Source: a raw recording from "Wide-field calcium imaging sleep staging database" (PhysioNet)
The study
A collection of GCaMP recordings from 12 mice at 16.81 Hz, in which the authors scored each 10 s epoch as wake, NREM sleep, REM sleep or artefact. It pairs cortical imaging with sleep staging.

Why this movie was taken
It is one recording of many, and this minute was chosen to hold a change of state if there was one, not for what it shows. Mouse Ms2 is filmed live by widefield imaging of the whole dorsal cortex; the front of the brain appears to be up. GCaMP reports calcium. The authors scored the six 10 s epochs as awake, awake, NREM sleep, awake, awake, awake. No stimulus is stated. Grey shows change from baseline: mid-grey is baseline, white +1.4%, black -1.4%; outside the brain is black. One contrast is used throughout. There are 504 frames from 0 to 60 s (about 0.12 s apart), each the mean of 2. Enlarged 4-fold; scale not recorded. Single cells are not resolved. The whole-brain mean appears to have been removed, so shared slow waves are hidden and regions can look opposed.

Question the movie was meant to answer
Does the pattern of calcium signal across the dorsal cortex differ between epochs scored as different states, and if so where and when?

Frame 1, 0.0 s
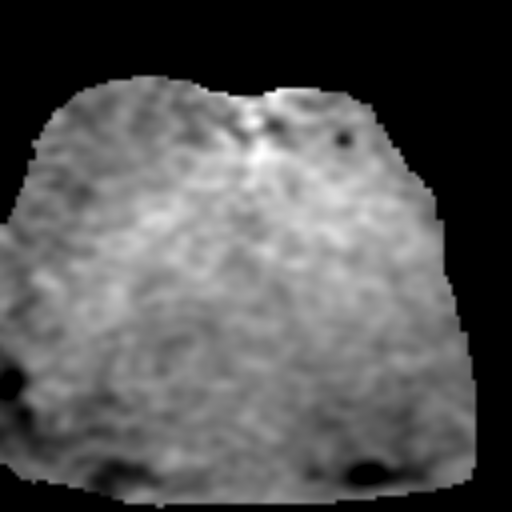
The cortex of both hemispheres is being filmed through the skull or a window, with frontal and motor areas toward the front, somatosensory areas to the sides, retrosplenial cortex along the midline and visual cortex at the back. When neurons fire, calcium enters and GCaMP brightens, so each patch sums many cell bodies, dendrites and axons; in modelled GCaMP mouse lines most light comes from below layer 1 (PMC7647397), but the line used here is not stated. In other mouse work, arousal systems (acetylcholine, noradrenaline) keep awake cortex desynchronised, with shifting regional activity. In NREM sleep, cortical and thalamic cells alternate between firing and silence, producing large slow waves. The experiment asks whether such a switch appears across the cortical map; because the shared signal appears to have been removed, only regional differences can show it.

The mouse is now in an epoch scored awake. Medial frontal and adjoining motor-somatosensory cortex sits modestly above the rest on both sides, strongest at the front midline, while posterior cortex is near or below baseline. This roughly bilateral gradient fits callosal and common thalamic drive coupling the hemispheres, and may reflect movement or arousal, though behaviour is not shown. The very dark foci along the posterior and lateral margins are probably large veins or blood-volume effects, rather than silenced neurons. One frame cannot establish state.

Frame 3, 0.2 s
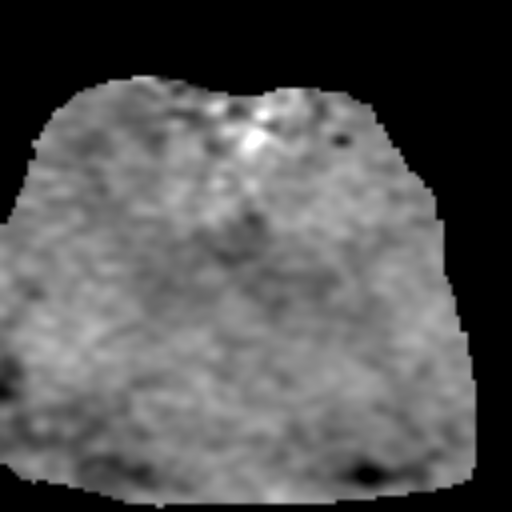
The awake cortex is losing its frontal-to-posterior gradient within about a quarter of a second. The broad medial frontal and motor-somatosensory elevation weakens on both sides by 0.1 s. By 0.2 s a midline patch behind frontal cortex, with the medial sensorimotor cortex flanking it, sits near or slightly below baseline, while lateral and posterior cortex has drifted up toward baseline or just above.

The medial swing is about half a percent in two frames, on both sides at once. Medial neurons may have reduced their firing, letting GCaMP release calcium, with callosal or thalamic input keeping the hemispheres together. But so brief a front-to-back exchange is also what a shared fluctuation of unequal strength would leave once the brain mean is removed, and pulsation of blood vessels can be this fast, so the drop alone does not show that firing fell.

The front-midline focus stays bright but changes shape between frames, so I would now attribute it at least partly to a midline vessel or tissue motion. Such brief regional shifts are expected in wakefulness and mark no state change.

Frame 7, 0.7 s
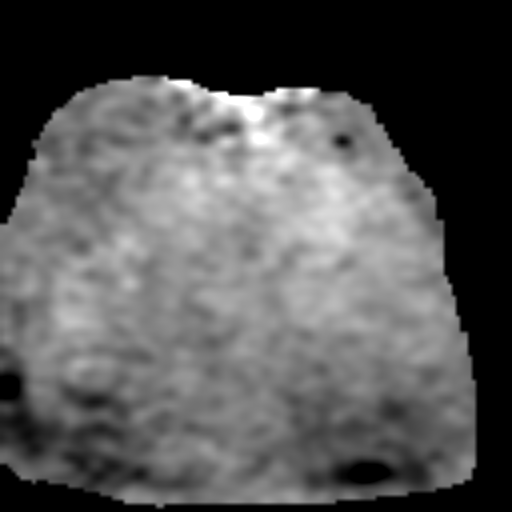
The awake cortex is re-establishing the front-to-back gradient it briefly lost. By 0.7 s frontal-motor cortex is above baseline on both sides, more strongly in one hemisphere, with a weaker lateral somatosensory rise in the other. Posterior, probably visual, cortex has sat lower on both sides since 0.4 s. Sensorimotor networks may be gaining drive, perhaps from movement or whisking, but behaviour isn't shown, and mean removal could turn a frontal rise into an apparent posterior fall.

The return is not smooth: the gradient appears by 0.4–0.5 s, weakens at 0.6 s and is strongest at 0.7 s. The midline patch behind frontal cortex fades, darkens again at 0.6 s and fades once more, in the same place. Such repetition suits a pulsating vessel or slight brain motion better than neurons falling silent. The widening dark posterior foci also suggest a blood-volume contribution. Nothing here indicates a state change.

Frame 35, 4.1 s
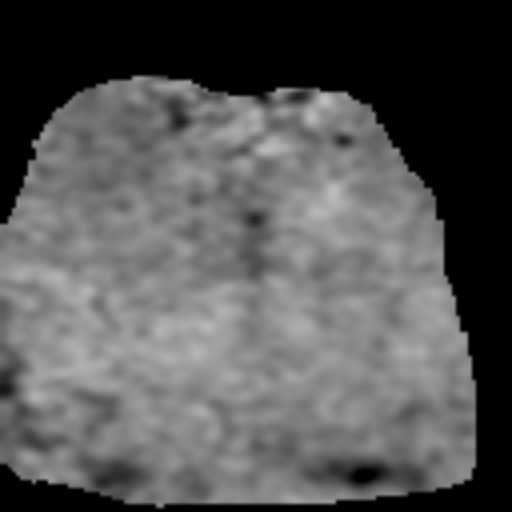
The awake cortex holds a lopsided frontal bias for about three seconds, in surges, then flattens and slightly reverses it. Frontal-motor cortex of the hemisphere that was stronger at 0.7 s stays above baseline through 3.9 s and peaks at 1.7 s and 3.1–3.2 s, with a weaker rise in its partner each time. Between the surges, at 2.3–2.5 s, the bias nearly disappears and that hemisphere's posterior, probably visual, cortex rises just above baseline before falling again. A last surge at 3.8 s is gone by 4.1 s, when parietal cortex on both sides sits just above baseline. A one-sided bias this long suggests repeated local sensorimotor drive, perhaps limb or whisker use, adding to shared input; unequal haemodynamics could also contribute. Mean removal leaves open whether posterior neurons became more active or frontal ones less.

The midline patch comes and goes at one spot, then extends into a streak along the midline at 4.1 s. That shape favours the sagittal sinus or slight brain motion over silenced neurons. Nothing here departs from the awake score.

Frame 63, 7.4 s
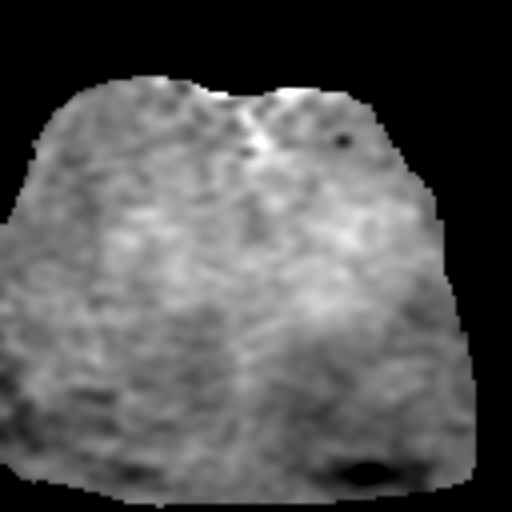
Sensorimotor cortex is becoming jointly active in both hemispheres, in repeated brief surges, after a quiet spell. A weak bilateral rise at 4.7 s is gone by 5.1 s, and the map stays nearly flat to about 6.0 s. The leading hemisphere's sensorimotor cortex then climbs, and at 6.6 s it jumps by about a third of a percent within one frame while posterior, probably visual or parietal, cortex falls behind it. It slips back at 6.7 s, surges again at 6.8 and 7.0 s, eases, and by 7.4 s the opposite hemisphere has a clear but weaker matching patch.

Many neurons there have probably raised their firing together; in other mice, facial movements accompany raised somatosensory and motor signal in wakefulness (PMC9653484), though no behaviour is shown here. The leading side is raised first and the partner joins strongly only at 7.4 s, which fits callosal recruitment but equally a growing shared thalamic drive. The fairly sharp rear border suggests a boundary between cortical areas. The frame-to-frame jumps may include pulsation, and mean removal could deepen the posterior fall. This remains compatible with the awake score.

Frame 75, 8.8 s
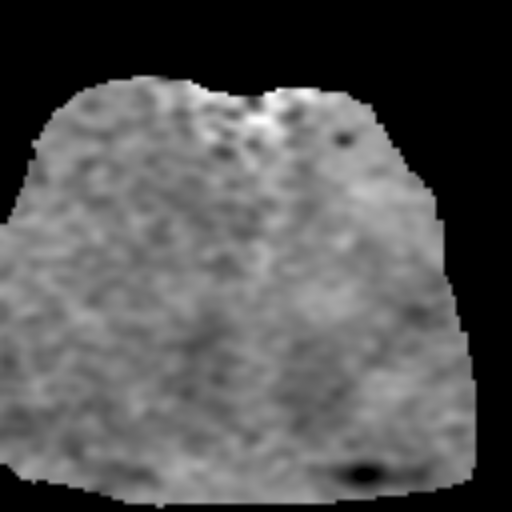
The paired sensorimotor activation is winding down in repeated rebounds, outlasting itself in the hemisphere where it began. Both sides drop sharply at 7.6 s, recover fully in the leading hemisphere at 7.8 s and surge again at 8.0 s. The weaker side then sinks toward the background, while the leading side narrows by 8.3 s to a compact patch at the rear of its sensorimotor cortex. That patch dims, is strong again at 8.6–8.7 s, about 0.6% above the brain mean, and is only faint at 8.8 s. Neurons there were probably driven longer, perhaps by a limb or trunk representation; as firing falls, calcium is cleared and GCaMP dims. The rebounds argue against a single burst followed by passive indicator decay.

Behind the patch, low signal is clearest in paired zones flanking the midline at 7.9 s and again, faintly, at 8.8 s, probably retrosplenial or medial visual-parietal cortex. More lateral posterior cortex on the leading side returns to about baseline, so the posterior low is not uniform. That makes a regional difference more likely, though mean removal still prevents calling it suppression. Nothing yet suggests leaving wakefulness.

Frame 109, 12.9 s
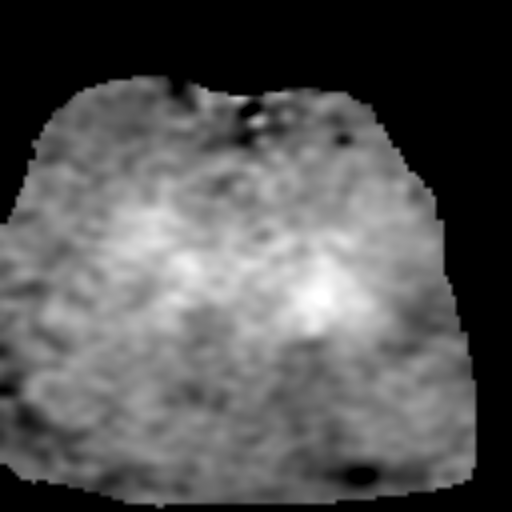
Sensorimotor cortex is activating again in two episodes, a broad frontal-motor one and then a stronger one centred where the last event ended. From 9.5 to 10.5 s frontal-motor and medial sensorimotor cortex is raised on both sides by about 0.4%, with posterior cortex low; this fades by 10.7–11.0 s. At 11.6 s paired anterolateral patches appear briefly. From 12.3 s the sensorimotor pair rises and stays up, building over half a second to a peak at 12.9 s, about 1.2% in the compact rear patch of the leading hemisphere and 0.7% opposite, while frontal cortex returns to about baseline.

The recruited neurons have probably raised their firing together through shared thalamic and callosal drive. The move from frontal-motor to more posterior patches could reflect different networks or body parts joining a movement. The repeated peak suggests a consistently engaged local circuit rather than a random fluctuation, and the sustained rise is harder to dismiss as flicker.

Meanwhile the front-midline focus switches from bright to dark with fine-grained texture, which supports vessel or brain motion there and would fit a movement. The pattern fits continued wakefulness.

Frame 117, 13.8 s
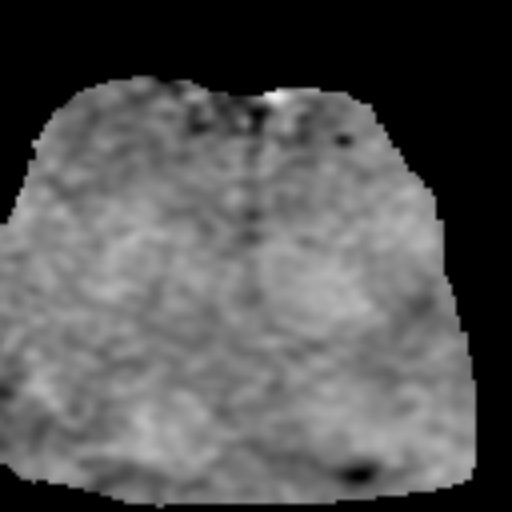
Sensorimotor cortex is falling quiet again in two steps, while posterior cortex recovers from its low. Both hemispheres lose about half their elevation by 13.1 s, then hold there together through 13.4 s, the compact rear patch of the leading side staying higher than its partner. After a dip at 13.5 s and a brief return at 13.6 s, both sink by 13.7 s to a faint, broad remnant. Because the two sides hold and fade in parallel, the lingering drive was probably shared, through thalamic or callosal input, and not confined to one local group. The hold also argues against simple calcium clearance after a single burst, as in the previous event.

Posterior, probably visual, cortex rises slightly above baseline from about 13.4 s and is raised on both sides by 13.8 s. Mean removal could explain the return to baseline, but the localised, paired patches hint at modest visual-area activity.

At 13.8 s a narrow dark line follows the midline back from the front, supporting a sagittal sinus or motion signal rather than silenced neurons. Nothing here suggests the mouse has left wakefulness.

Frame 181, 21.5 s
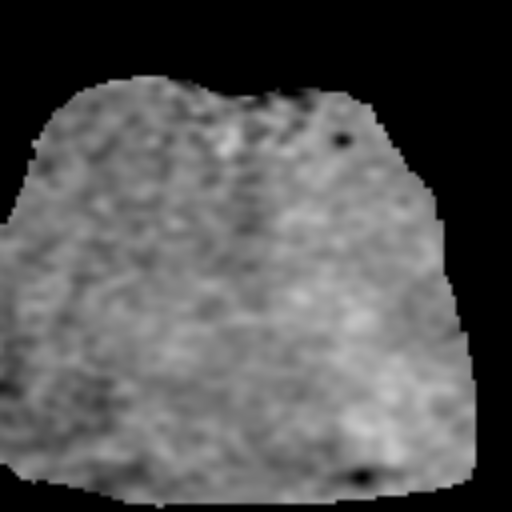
The cortex crosses into the epoch scored NREM at 20 s in the middle of a sustained activation of the leading hemisphere's compact sensorimotor patch. Before that the map alternates. Sensorimotor cortex rises on both sides at 14.0 s and again at 14.9 s, strongest in the compact patch; between these, at 14.3–14.4 s, the leading side's posterior cortex is raised instead. By 16.3 s sensorimotor cortex is low and posterior, probably visual, cortex raised on both sides, and at 17.7 s frontal-motor cortex opposite the leading side is modestly raised. From 19.1 s the compact patch lights up and stays up, reaching about 1.1% at 19.9 s with only a weak partner, and it fades only after 20.3 s. By 21.5 s activity favours the leading side's posterior cortex, while the opposite posterior-lateral cortex is low.

The same local circuit is therefore engaged continuously across the scoring boundary. This weakens my movement explanation and favours spontaneous network activity, although a brief arousal remains possible, and 10 s scoring cannot place sleep onset within the event. NREM slow waves shared across cortex could be present but removed with the brain mean.

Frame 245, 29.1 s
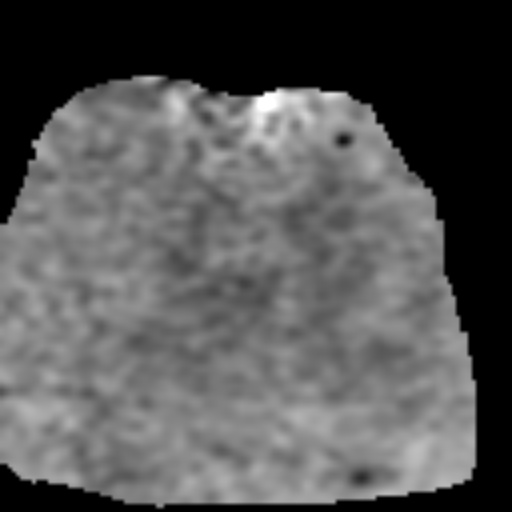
The cortex in the NREM-scored epoch moves its activity back from frontal-motor to parietal and somatosensory areas, in repeated episodes, with one hemisphere leading. The clearest comes at 22.1–22.5 s: parietal cortex rises on both sides by 0.6–0.8% while frontal-motor cortex falls on both sides. Weaker versions follow at 23.1 s and 23.6–24.2 s. At 26.5–27.4 s the opposite frontal-motor cortex falls deepest, near -0.8% at 26.8 s, as the leading side's compact sensorimotor patch peaks. The patch is up again at 28.2–28.5 s, then collapses: by 29.1 s medial sensorimotor cortex is low on both sides and the hemispheric lead is gone.

Local circuits probably keep re-engaging, with callosal or thalamic coupling recruiting the other side only at times. In other mice imaged with the shared signal removed, somatosensory cortex was more active in NREM and motor cortex in wakefulness (PMC9653484), which this backward shift resembles. But local differences in firing and silence, haemodynamics and mean removal could all contribute, and one episode cannot make it a sleep signature.

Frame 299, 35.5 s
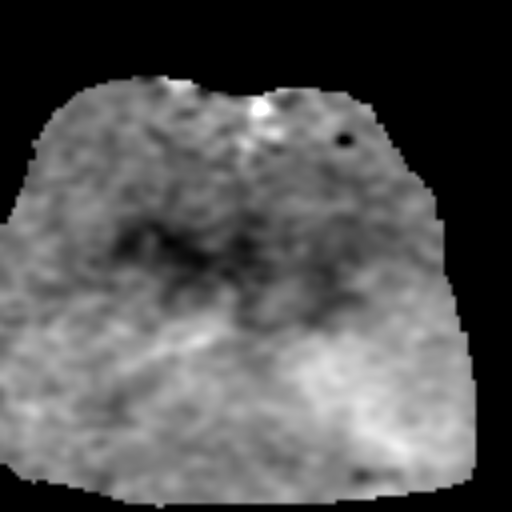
The cortex re-enters the wake-scored period at 30 s as its sensorimotor cortex changes from raised to low. The leading side's compact patch, already back near baseline, rises only slightly around 30 s. At 29.5–29.9 s and, strongly, at 30.3–30.9 s frontal-motor cortex is low on both sides and parietal cortex raised by about 0.5%, as in the NREM epoch. That clears by 31.1 s, lateral somatosensory cortex of the leading side stays raised, and from 31.5 s medial sensorimotor cortex is low on both sides. The leading side recovers to about baseline at 33.4–35.0 s, but the other stays low, dips sharply at 34.5 and 34.8 s and reaches -1% at 35.5 s, with parietal and visual cortex raised behind, chiefly on the leading side.

Medial sensorimotor firing is probably declining as drive shifts to posterior networks, though mean removal exaggerates their opposition. A low lasting seconds under the quicker dips could also be blood: in mouse cortex, blood absorption alone can change fluorescence by about 1% (PMC12119086), and the branching texture suggests that vessels contribute. The same reversal appeared in wake at 16.3 s, so it marks neither sleep nor, by itself, awakening.

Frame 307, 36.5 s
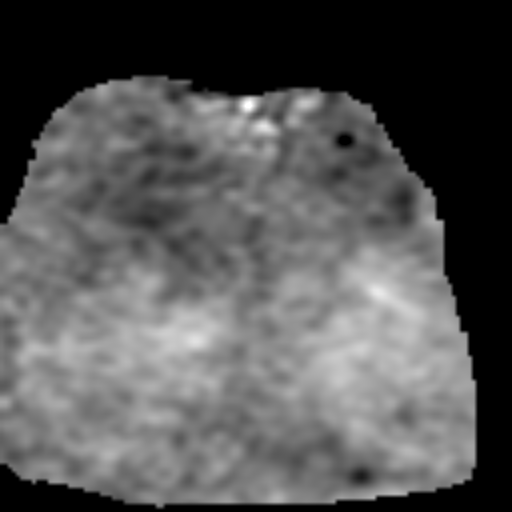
The low in medial sensorimotor cortex weakens and spreads forward over about a second, while activity behind it spreads forward and becomes more bilateral. The low eases at 35.7 s, deepens again by 35.9 s, when frontal-motor cortex falls with it, and largely clears from the midline and one hemisphere at 36.0 s. By 36.4 s it lies mainly in frontal-motor cortex of the originally lower hemisphere, with a smaller anterolateral low opposite. By 36.5 s parietal and rear somatosensory cortex is raised on both sides.

Medial neurons have probably partly resumed firing as frontal drive falls, with recruitment passing forward through cortico-cortical or thalamic links. A travelling wave is possible, but neighbouring areas switching in turn would look similar. The posterior rise weakens and strengthens along with the low, which fits one shared opposing pattern, partly imposed by mean removal. The dip's return within about 0.2 s is too quick for slow blood volume, but it rides on a low that has underlain the medial cortex of one hemisphere for four seconds, so a slower vascular part is not excluded. Pulsation or motion could add to the quick part. This single fluctuation in a wake-scored epoch does not indicate sleep.

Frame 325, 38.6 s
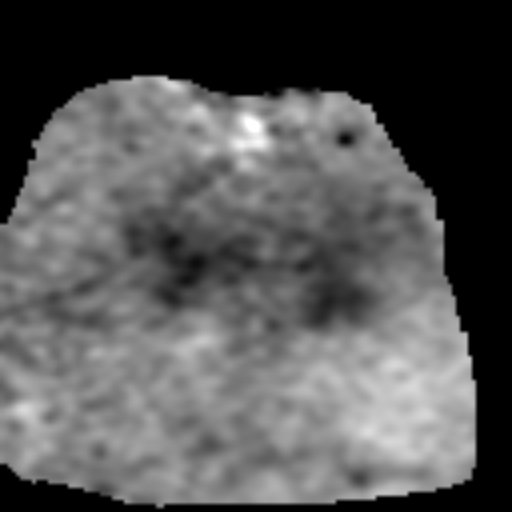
Medial sensorimotor cortex is falling low again, this time as a matched pair across the midline, while frontal cortex recovers. The low shifts back from frontal-motor cortex by 36.9 s, deepest in the hemisphere that was already lower. It eases to its weakest at 37.3 s, drops on both sides at 37.5 s, and then alternates: partial recovery at 37.9 s, a deep dip at 38.1 s, recovery at 38.2–38.3 s and two distinct patches by 38.5–38.6 s. The side that was already lower never returns to baseline in between. Many neurons there have probably reduced firing together, through withdrawn thalamic drive or recruited inhibition, with callosal links helping match the sides; the dips a few tenths of a second apart could also carry breathing or pulse.

The forward shift I described at 36.5 s did not continue, which weakens the travelling-wave reading and favours repeated switching within one sensorimotor network. The broad parietal rise fades at first; from 37.9 s a posterior-lateral, perhaps visual, rise develops mainly opposite the first low. That lopsidedness suggests regional activity beyond mean removal, though unequal blood volume could contribute. Because this occurs in a wake-scored epoch, paired lows cannot by themselves indicate sleep.

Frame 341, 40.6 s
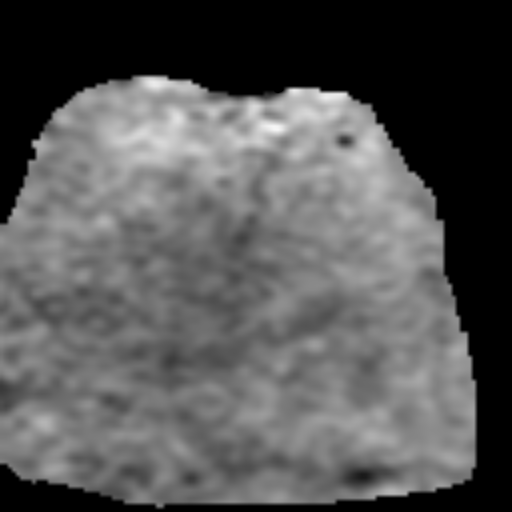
Medial sensorimotor cortex holds its paired low for another second and a half, then releases most of it. The low eases by half at 39.0 s, deepens on both sides to about -1% at 39.1–39.2 s and persists to 40.3 s. The second hemisphere's medial cortex lets go first, from about 39.7 s, while its rear patch and the whole first-low side stay down. By 40.6 s only shallow remnants are left and frontal-motor cortex is modestly raised.

Neurons there have probably regained thalamic or cortical drive, the two sides being coupled but not locked. The change of half a percent within 0.2 s at 39.0–39.2 s is too quick for blood volume, but pulsation, motion or a shared fluctuation left unequal by mean removal could produce it as well as firing; the slow low beneath it could be neuronal or vascular.

Posterior-lateral, perhaps visual, cortex becomes raised on both sides by 39.2 s, still more strongly opposite the first low, and has largely flattened by 40.6 s. This tighter pairing with the low strengthens the case for one opposing network pattern, partly imposed by mean removal. The episode ends within wake-scored time, so its release marks no scored change of state.

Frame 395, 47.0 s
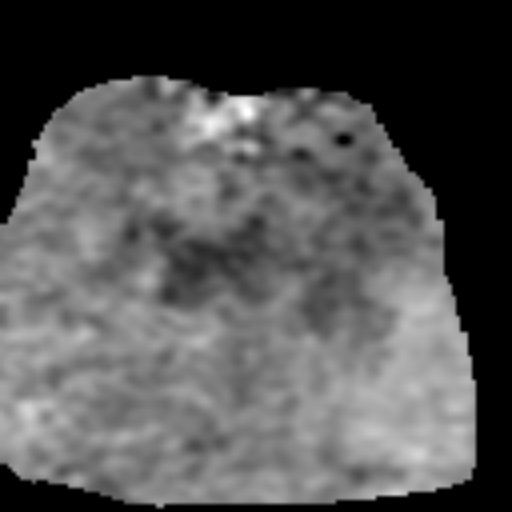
Awake medial sensorimotor cortex stays low on one side throughout, dipping repeatedly on both, but frontal and posterior areas no longer follow it in a fixed way. Sharp paired dips come at 41.0 and 41.4 s. At 42.6–42.9 s frontal-motor cortex is low on both sides, reaching farther back in one hemisphere, while parietal cortex is raised; by 43.8 s the map is nearly flat. From 45.2 to 45.9 s the opposite arrangement holds: frontal cortex is broadly raised, by about half a percent, while sensorimotor patches sink to about -0.9% and parietal cortex falls with them. At 47.0 s the medial low remains, frontal-lateral cortex has fallen on one side, and posterior-lateral, perhaps visual, cortex behind it is raised.

Medial neurons are probably losing drive while frontal and posterior networks receive partly separate input. A sensorimotor low deep enough to match 39.2 s, yet joined by a parietal fall, weakens my single opposing-pattern reading. Mean removal still exaggerates the opposition, and the low's fine texture at 47.0 s suggests vessels or motion contribute. A sustained low with quicker dips riding on it could combine lost drive with blood volume. All of this lies within wake-scored time.

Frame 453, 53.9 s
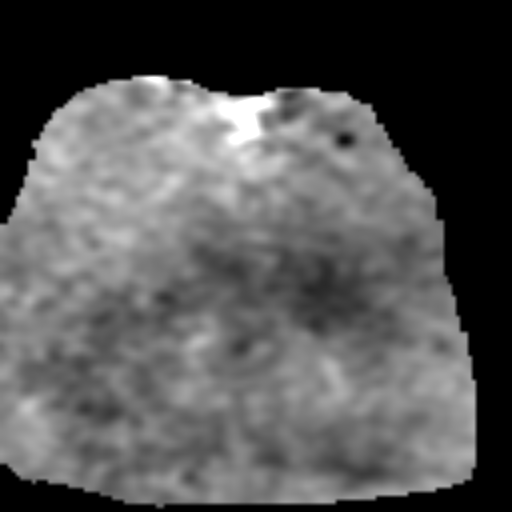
Awake sensorimotor cortex undergoes its broadest low so far, then partly separates from the posterior activity that accompanied it. The low is below baseline in both hemispheres throughout. It deepens at 47.6 and 48.2 s, and from 48.9 to 49.4 s takes in much of frontal-motor cortex, with posterior-lateral, perhaps visual, cortex raised. Frontal cortex then recovers, and from 50.1 to 50.7 s the low is deepest, about -1.2%, in one hemisphere's compact rear patch. The strongest opposition comes at 52.4–52.8 s: frontal and sensorimotor cortex is low on both sides while visual cortex reaches about +1.3% in the hemisphere of that patch. Within a quarter of a second much of this collapses. By 53.9 s the posterior rise has gone and frontal cortex is raised, yet the compact patch stays near -0.8%.

Sensorimotor neurons have probably lost shared thalamic or cortical drive. The two regions swing together at 52.8 s, as one opposing pattern or mean removal would predict, but the patch outlasting the posterior rise shows that they are not locked. The dark midline track at 52.7 s is probably vascular or motion-related. This strong opposition lies within wake-scored time, so its strength does not identify sleep.

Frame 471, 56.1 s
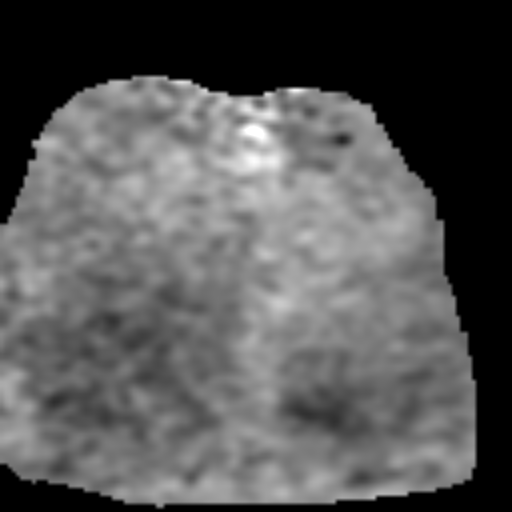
Awake sensorimotor cortex keeps its compact low for over a second more, then hands the low to the opposite hemisphere and to posterior cortex. The patch holds near -1% from 54.0 to 54.4 s, eases for a single frame at 54.6 s, and is low again, now with a partner, from 54.8 to 55.3 s. At 55.5 s it lets go within one frame, leaving the other hemisphere with most of the low. By 56.1 s the first side's sensorimotor cortex is slightly raised, while a compact low sits in its medial posterior, perhaps visual-parietal, cortex and a broader one spans sensorimotor to posterior cortex opposite.

Sensorimotor neurons on the first side have probably regained drive while posterior networks lost theirs. The one-frame easing is as brief as the flicker running through the map, so it is not good evidence that firing returned; the release at 55.5 s is, because it lasts. The unequal timing suggests loosely coupled hemispheres. Mean removal may deepen the posterior lows, but their patchiness suggests regional activity or blood volume. This backward shift within wake-scored time could resemble travel, but sequential switching fits equally well.

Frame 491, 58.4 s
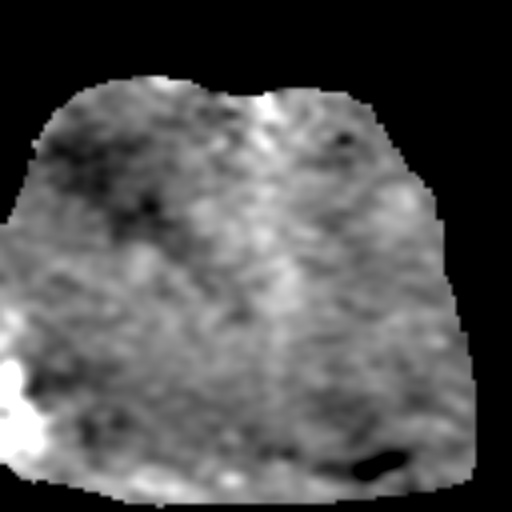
The awake cortex settles toward a flat map, then enters an abrupt disturbance that is probably mostly brain movement. The broad low in one hemisphere and the compact posterior low in the other fade through 57.3 s, as if those networks were regaining shared drive; a mild lateral, probably somatosensory, low appears opposite the broad one at 56.9 s and also fades.

From 57.6 to 58.1 s frontal cortex is mildly low on both sides, about -0.3%, as a shared loss of frontal drive would produce. Then the sides part. Both posterior-lateral margins brighten at 58.1 s; from 58.2 s one begins to saturate while dark foci appear at the opposite rear edge. At 58.3 s a thin dark track, shaped like a surface vessel, crosses the formerly broad-low hemisphere toward the midline, and at 58.4 s a darker oblique band of anterolateral frontal-motor cortex meets its outer end. Such extremes at edges, with a vessel standing out, suggest shifting tissue, perhaps as the mouse moves, so the band's depth cannot be read as firing alone. Movement would suit the awake score, but behaviour is not shown.

